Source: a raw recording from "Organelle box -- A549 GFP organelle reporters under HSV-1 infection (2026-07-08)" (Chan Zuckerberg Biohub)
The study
Live A549 human lung adenocarcinoma cells, each well carrying one GFP-tagged organelle marker, are left uninfected or given mCherry-tagged herpes simplex virus 1 (HSV-1) and imaged on a spinning-disk confocal.

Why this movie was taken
It is one field of many in a collection pairing organelle reporters with label-free imaging, with and without virus. Nobody chose it for what it shows. This is well B2, virus at MOI 3; other fields with this marker include uninfected controls. Top left: GFP-TOMM20 (mitochondrial outer membrane), a maximum projection that may not span the cells' whole depth. Top right: label-free phase reconstructed from brightfield, one plane. Bottom left: the virus's mCherry, a signal that fills infected cells, one plane. Bottom right: Hoechst (DNA), one plane. Seven frames, at 0, 3, 6, 9, 12, 15 and 18 h after virus was added; 0.351 µm per pixel. Cells can move, divide or detach unseen between frames. Fluorescence is reduced in size and shown at gamma 0.7 with fixed contrast, so the brightest parts can saturate; bleaching, drift and focus are uncorrected.

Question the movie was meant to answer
Over 18 h after virus is added, what, if anything, changes in the mitochondrial marker, cell shape, viral mCherry and DNA stain, and when?

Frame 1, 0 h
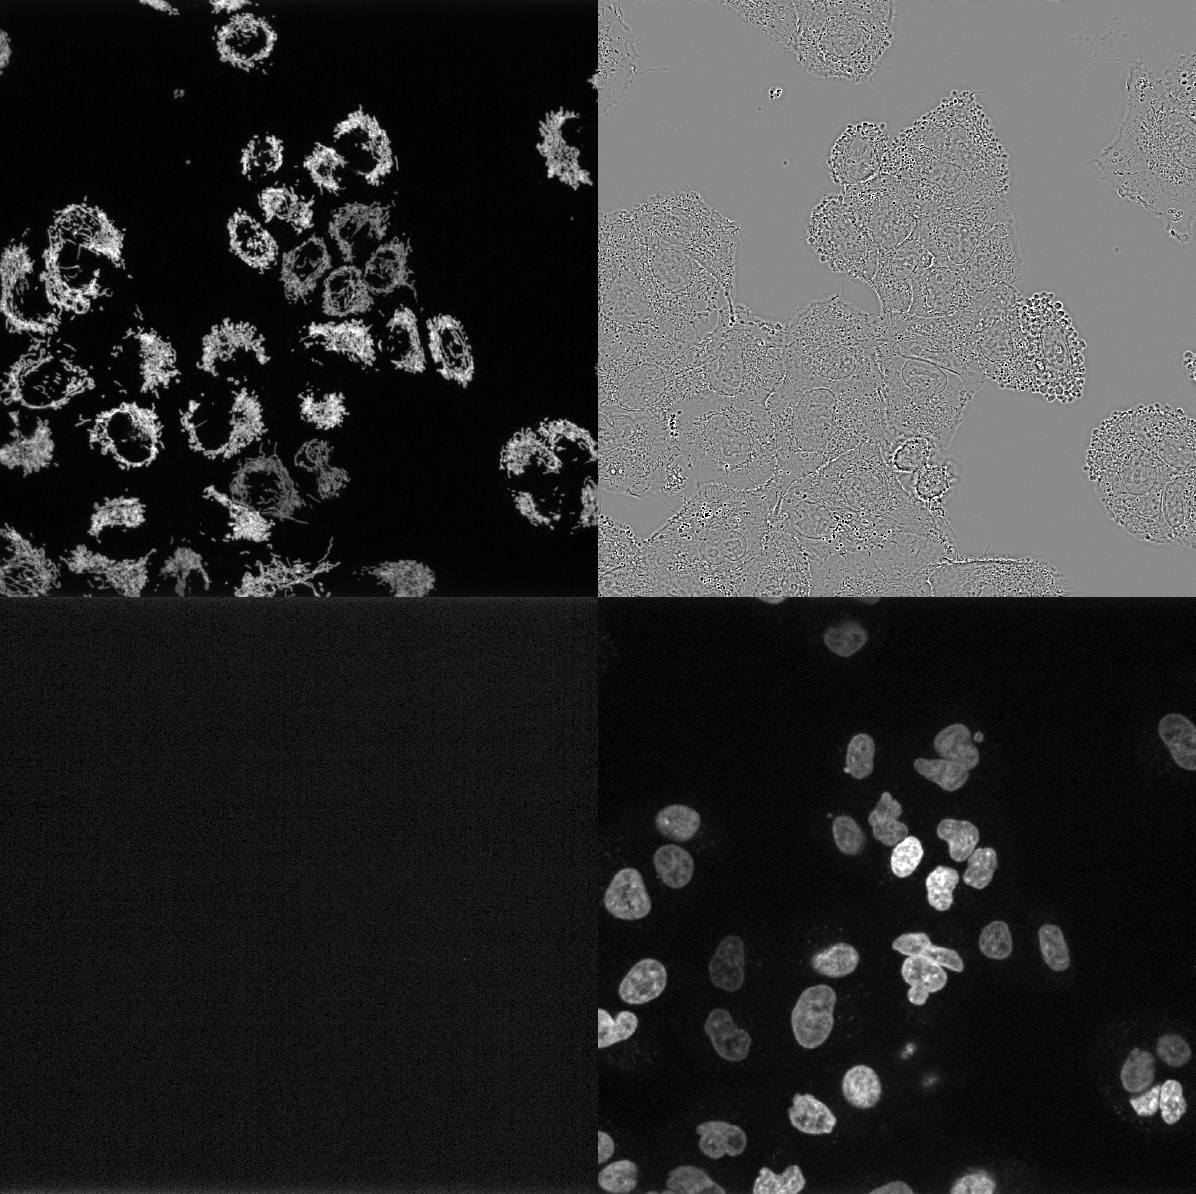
A549 cells, an epithelial-like line from a human lung adenocarcinoma, are growing here as flat, cohesive islands, and the experiment asks how HSV-1 remodels them. From other work, the virus fuses with the cell, its capsids travel along microtubules to nuclear pores, and the genome is released into the nucleus. There viral genes switch on in a cascade, DNA replicates in compartments that push host chromatin aside, and new capsids assemble. At MOI 3, Poisson statistics predict that about 95% of cells meet at least one infectious particle, though not in synchrony.

At 0 h the cells still look uninfected. mCherry is at background everywhere, as expected before viral genes are expressed; it cannot tell us whether virions have already bound. TOMM20 outlines mitochondria packed around the nuclei, with separate tubules reaching outward in the flatter cells, so the networks are mostly intact. Its brightness differs from cell to cell, probably through unequal reporter expression or cell thickness. Hoechst shows textured chromatin filling oval or lobed nuclei, with no cleared interior. The cells are spread and joined, some edged with round granules, possibly lipid droplets or vesicles. Two small rounded cells lie touching at an island's edge, each with its own dim mitochondria and a small bright piece of DNA. They are probably sisters finishing division, still standing tall so that the single plane cuts only part of their chromatin.

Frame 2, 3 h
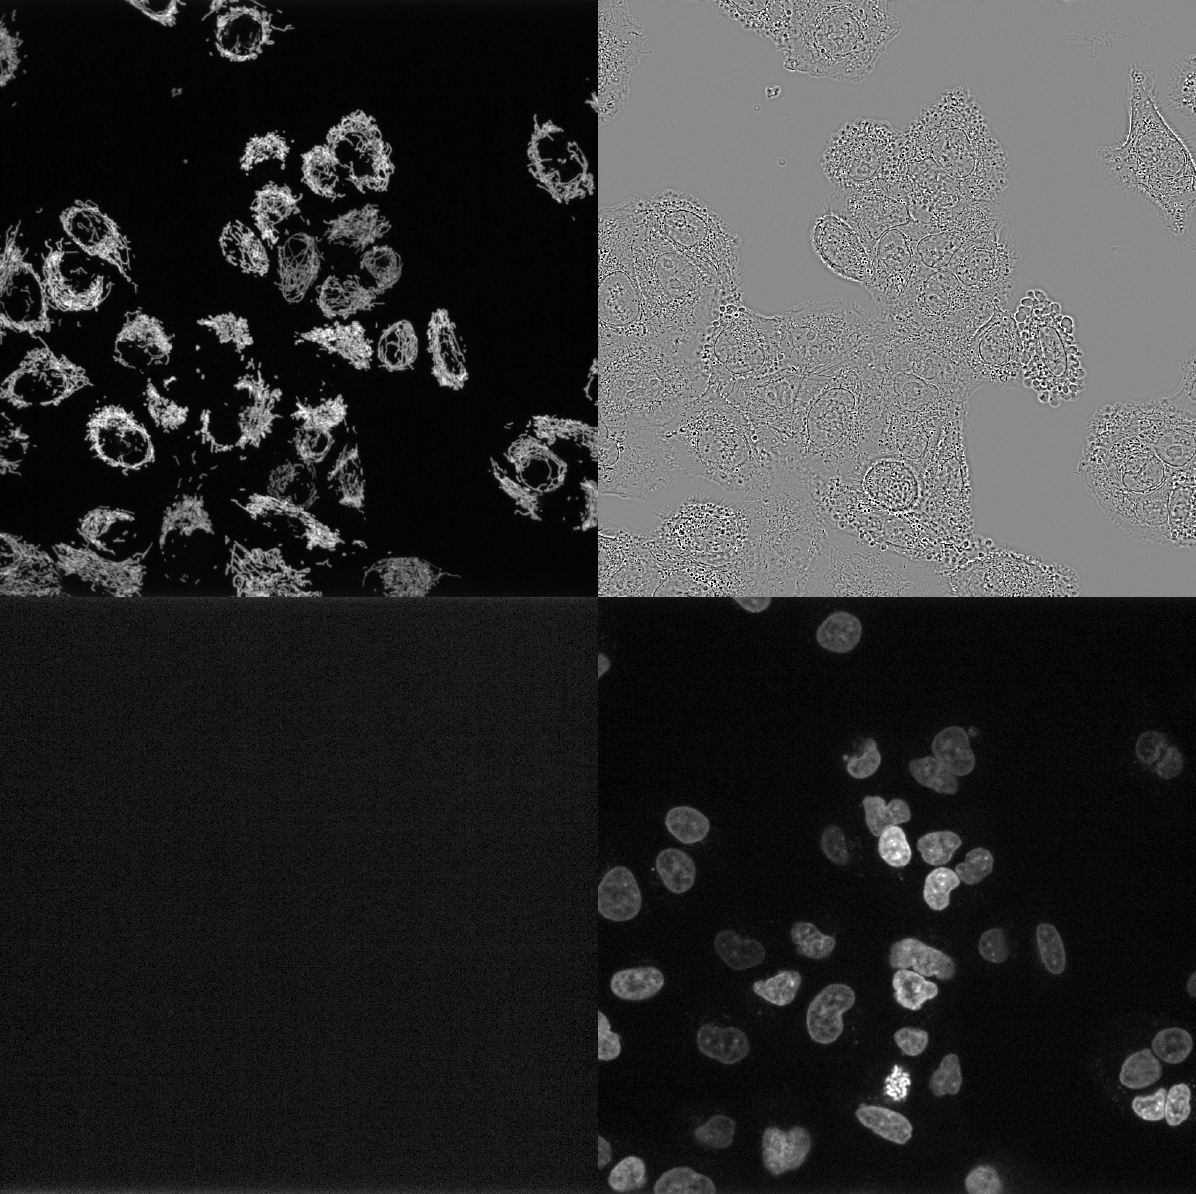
The culture is still behaving like a growing, uninfected one. mCherry remains at background, so viral expression is below detection at 3 h, though virus may already have entered and begun immediate-early transcription unseen. One cell has entered mitosis: it has rounded up, its chromatin has condensed into bright clumps, probably in prophase or prometaphase, and its TOMM20 network, already dim at 0 h, has changed from long tubules into short curved pieces. In other cells, Drp1-driven fission breaks up mitochondria at this stage.

The two small rounded cells of 0 h have flattened: two spread cells with intact nuclei and mitochondria occupy their place, as expected of sisters leaving division.

In many other cells, short, grainy mitochondria have become longer, clearer tubules, some arching around the nucleus. This suggests net fusion, though the average shift is still small: free tubule ends fall only from 13.8 to 12.9 per 35 µm of traced network. In three uninfected fields this measure shows no consistent drop over the same interval, so recovery from handling alone explains it poorly. An early response to infection or to the inoculum fits better, and focus may add to it. Interphase nuclei keep their chromatin texture without obvious clearing.

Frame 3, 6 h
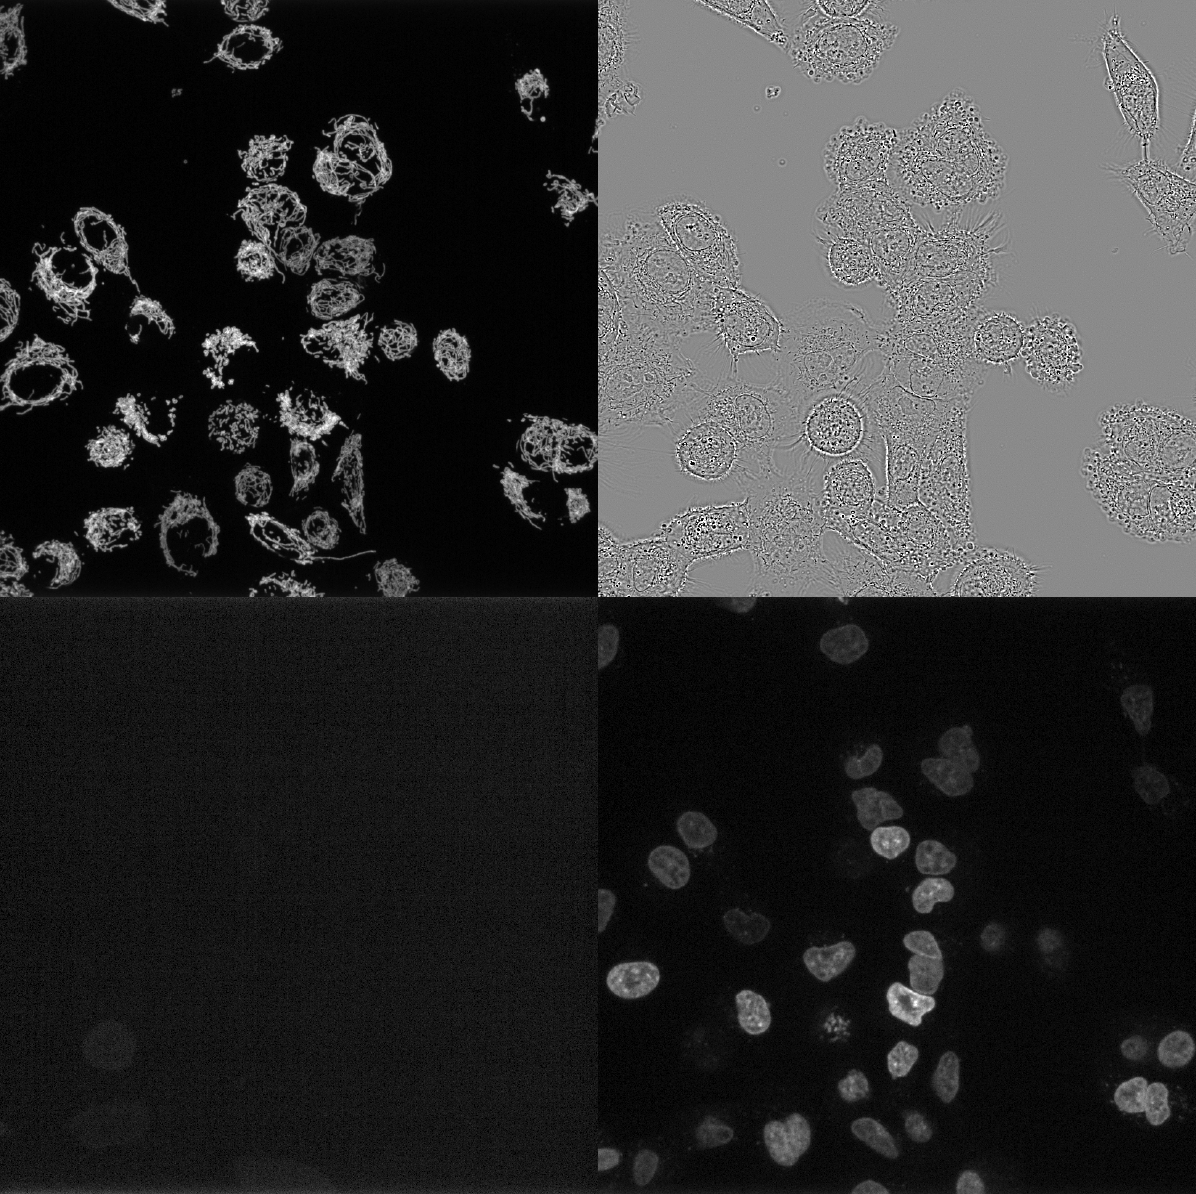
Viral gene expression has now reached detectable levels, with faint mCherry filling two cells at the lower left and a third at the bottom edge; a small contracted cell on the margin of the upper island is barely above background. The clearest positive cell has rounded up, and its open mitochondrial ring has become a compact ball; another has drawn in its margins. Several mCherry-negative neighbours have also contracted, some leaving retraction fibres, so shape change can run ahead of the reporter. HSV-1 is known to weaken adhesion and reorganise the cytoskeleton. Uninfected fields keep spreading over these hours, so growth or handling alone does not explain the contraction. Faint, blurred DNA in rounded cells probably reflects nuclei rising out of the single plane.

Mitochondrial elongation is now at its strongest: most cells carry long, smooth tubules, and free tubule ends have fallen to 10.9 per 35 µm of network, a drop not seen in uninfected fields. In other work, HSV-1 also made mitochondria longer and more branched (PMC9262197). A few central, mCherry-negative cells keep the short, swollen-looking clumps they had at the start.

The earlier mitotic cell has probably produced two small daughters with equally dim TOMM20, and another cell nearby has condensed its chromatin. On the right, the two close-set nuclei of one spindle-shaped outline at 3 h now sit in separate bodies joined by a thin bridge carrying a faint Hoechst thread. They may be sisters with trailing chromatin or a binucleate cell pulled apart. There is no clear chromatin margination.

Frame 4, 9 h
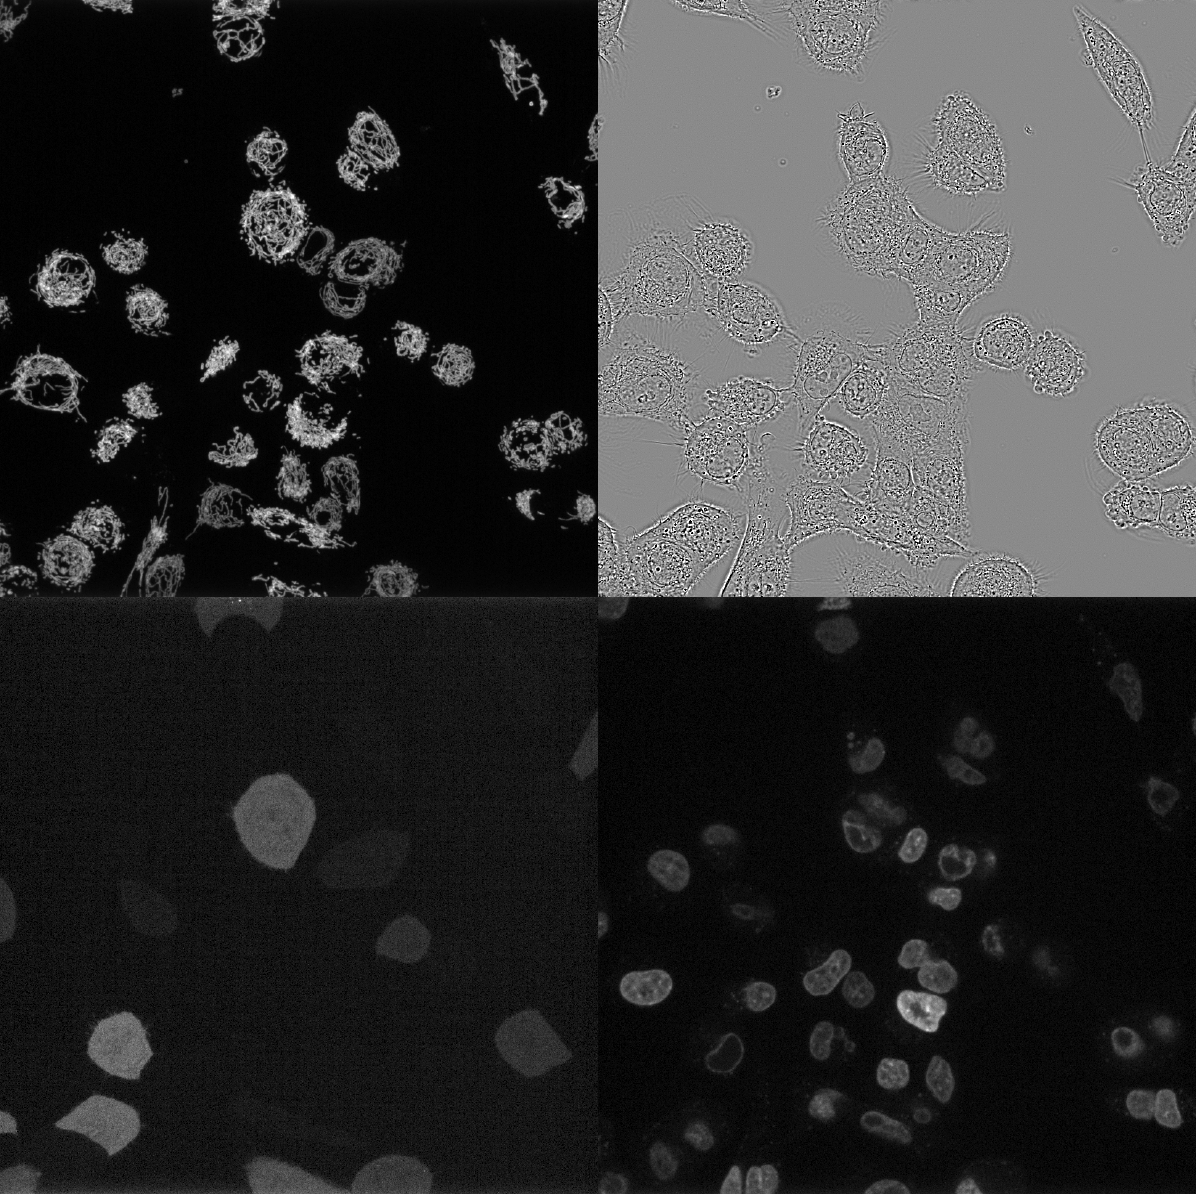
The infection has now entered its nuclear phase: some nuclei have pushed their chromatin to the rim, leaving a cleared interior. From other work, margination accompanies the expansion of HSV-1 replication compartments (PMC6832731), though they are not labelled here. The sharpest ring belongs to the strongly mCherry-positive cell at lower left, and rims also appear in the bright cell of the upper island and in its dim neighbour. Margination therefore does not require high reporter levels.

Viral expression has spread from three or four cells to about fourteen, with several more barely above background, at very unequal levels, consistent with asynchronous infection.

The bright upper cell is probably two cells fused. At 6 h a small contracted cell lay against a larger one with long tubules. One rounded body with even mCherry now holds two nuclei and a single mitochondrial ball, whose TOMM20 total roughly equals the two earlier networks combined. HSV-1 carries its own fusion machinery, although wild-type strains rarely fuse cells (PMC5962101); one cell sliding beneath the other is the main alternative. The ball is edged with short pieces, suggesting some fission. Yet the dim neighbour keeps long filaments, and some mCherry-negative cells keep the short mitochondria they began with, so the link remains loose. Several islands keep contracting, leaving fibres at their margins.

The rounded mitotic cell has probably divided into two small cells; one has a kidney-shaped nucleus beside small DNA bodies, possibly micronuclei.

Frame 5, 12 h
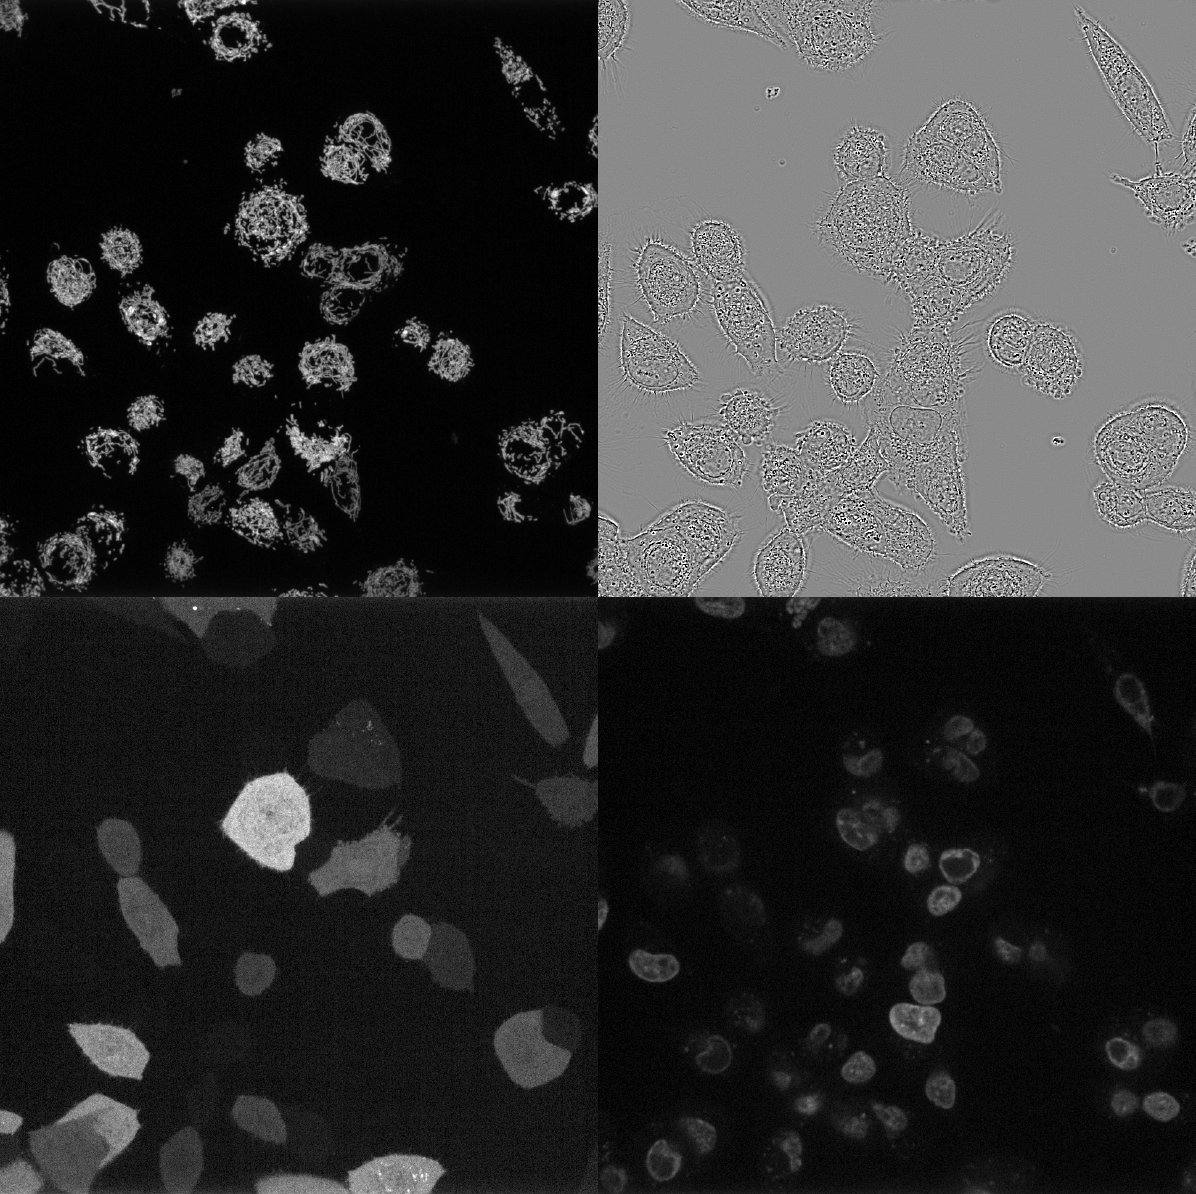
Infection has become the dominant state of the culture: mCherry now fills about thirty cells, counting the faintest, and the bright upper cell has brightened further. The new positives are mostly dim and probably late starters from the initial inoculum, though spread from the first infected cells is becoming possible. Specks in a few positive cells could be protein aggregates, vesicles or viral assemblies.

The mitochondrial link is tightening. The upper-right spindle cell and its bridged partner have both switched on mCherry, broken their long tubules into grains and cleared their nuclear interiors, while staying joined by the bridge. The bright cell's dim neighbour has gained mCherry, shortened many filaments and widened the cleared centre of its nucleus. Two dimly TOMM20-labelled, mCherry-negative cells in the lower centre keep long tubules, so fragmentation is more common with infection but not uniform. Across the field, free tubule ends have climbed to 14.6 per 35 µm of network, reversing the elongation seen at 6 h.

The left-hand sheet has separated into contracted cells fringed with retraction fibres, including two still mCherry-negative, again suggesting that shape change can precede detectable reporter. Cells now cover about 53% of the field, against 62% at 0 h, whereas uninfected fields approach confluence over the same time. Fainter nuclei may partly be rising out of focus.

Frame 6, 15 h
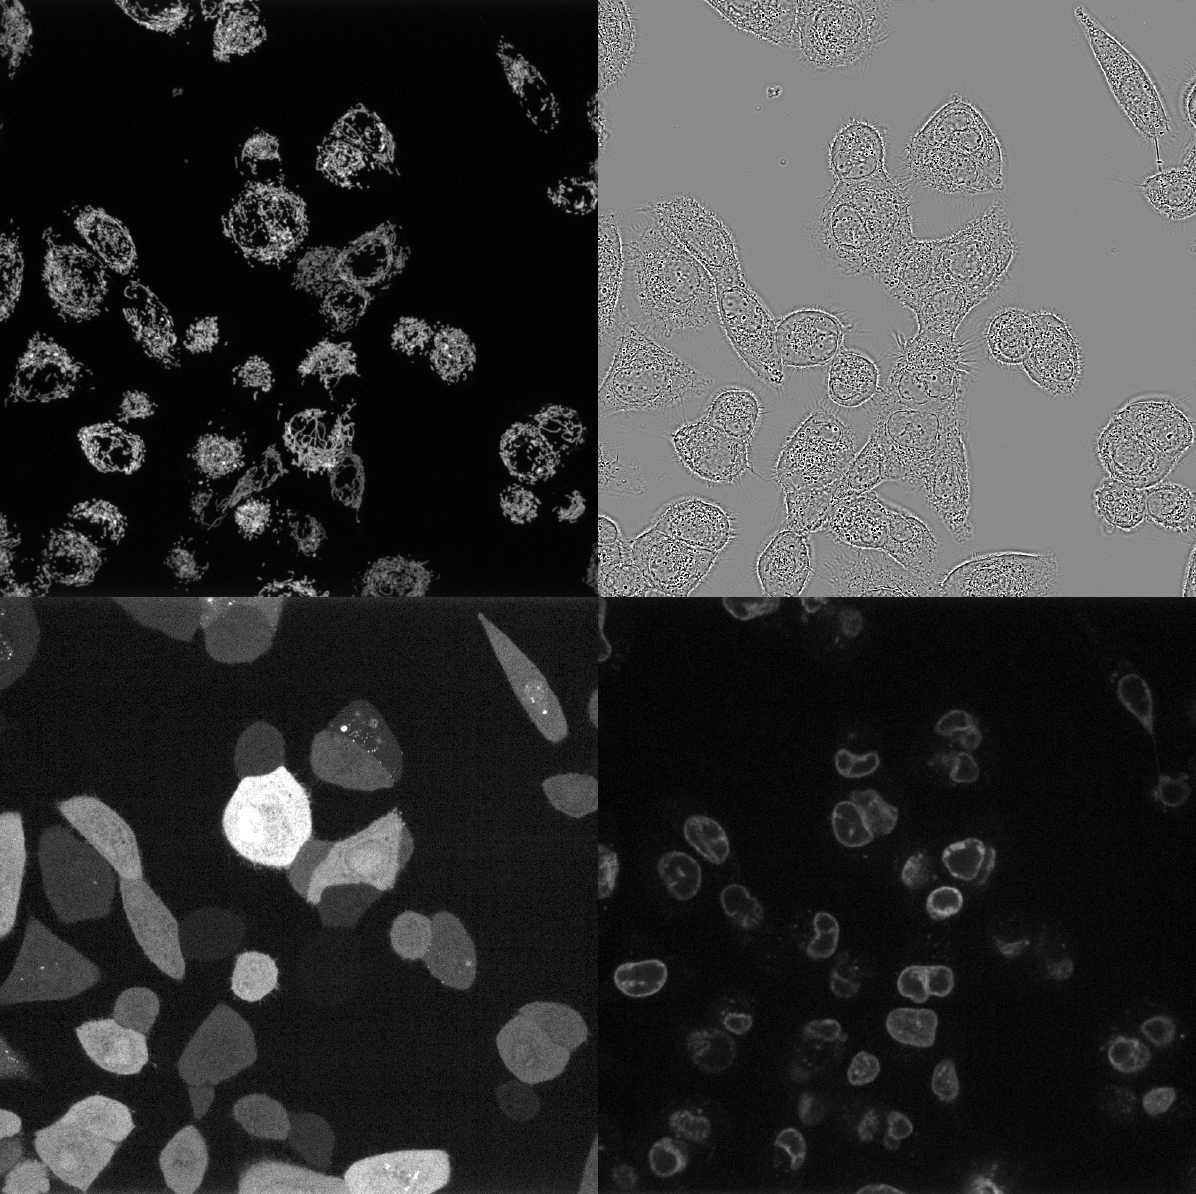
Infection has reached most of the culture: many formerly dark cells have switched on mCherry, including the small cell above the brightest one, which has itself brightened toward saturation. mCherry-positive cells now make up roughly two thirds of the cell-covered area. These late positives could be slow starters or second-round infections. Nuclear remodelling has advanced in parallel, with chromatin rims around cleared interiors now in many nuclei, including a lobed central nucleus whose cell has barely detectable mCherry. Sharper focus in flatter cells may exaggerate the increase.

Two contracted left-hand cells have gained mCherry, supporting the idea that they were already infected, but they have also spread again and redistributed their mitochondria. Contraction was therefore reversible, not a steady march toward detachment. In the lower centre, two small contracted cells have been replaced by one larger mCherry-positive cell with a single mitochondrial mass and probably two nuclei, perhaps a second fusion, though overlap is possible.

The paired cells of the upper island have brightened and broken their long mitochondrial filaments into shorter pieces. An mCherry-negative central cell does the opposite: its dense crescent of short mitochondria has opened into long, radiating tubules. It may be passing late through the elongation most cells showed at 3 to 6 h, so elongation before visible mCherry and fragmentation after it could be successive steps. More positive cells contain mCherry specks, still of unknown identity. No obvious lysis is visible.

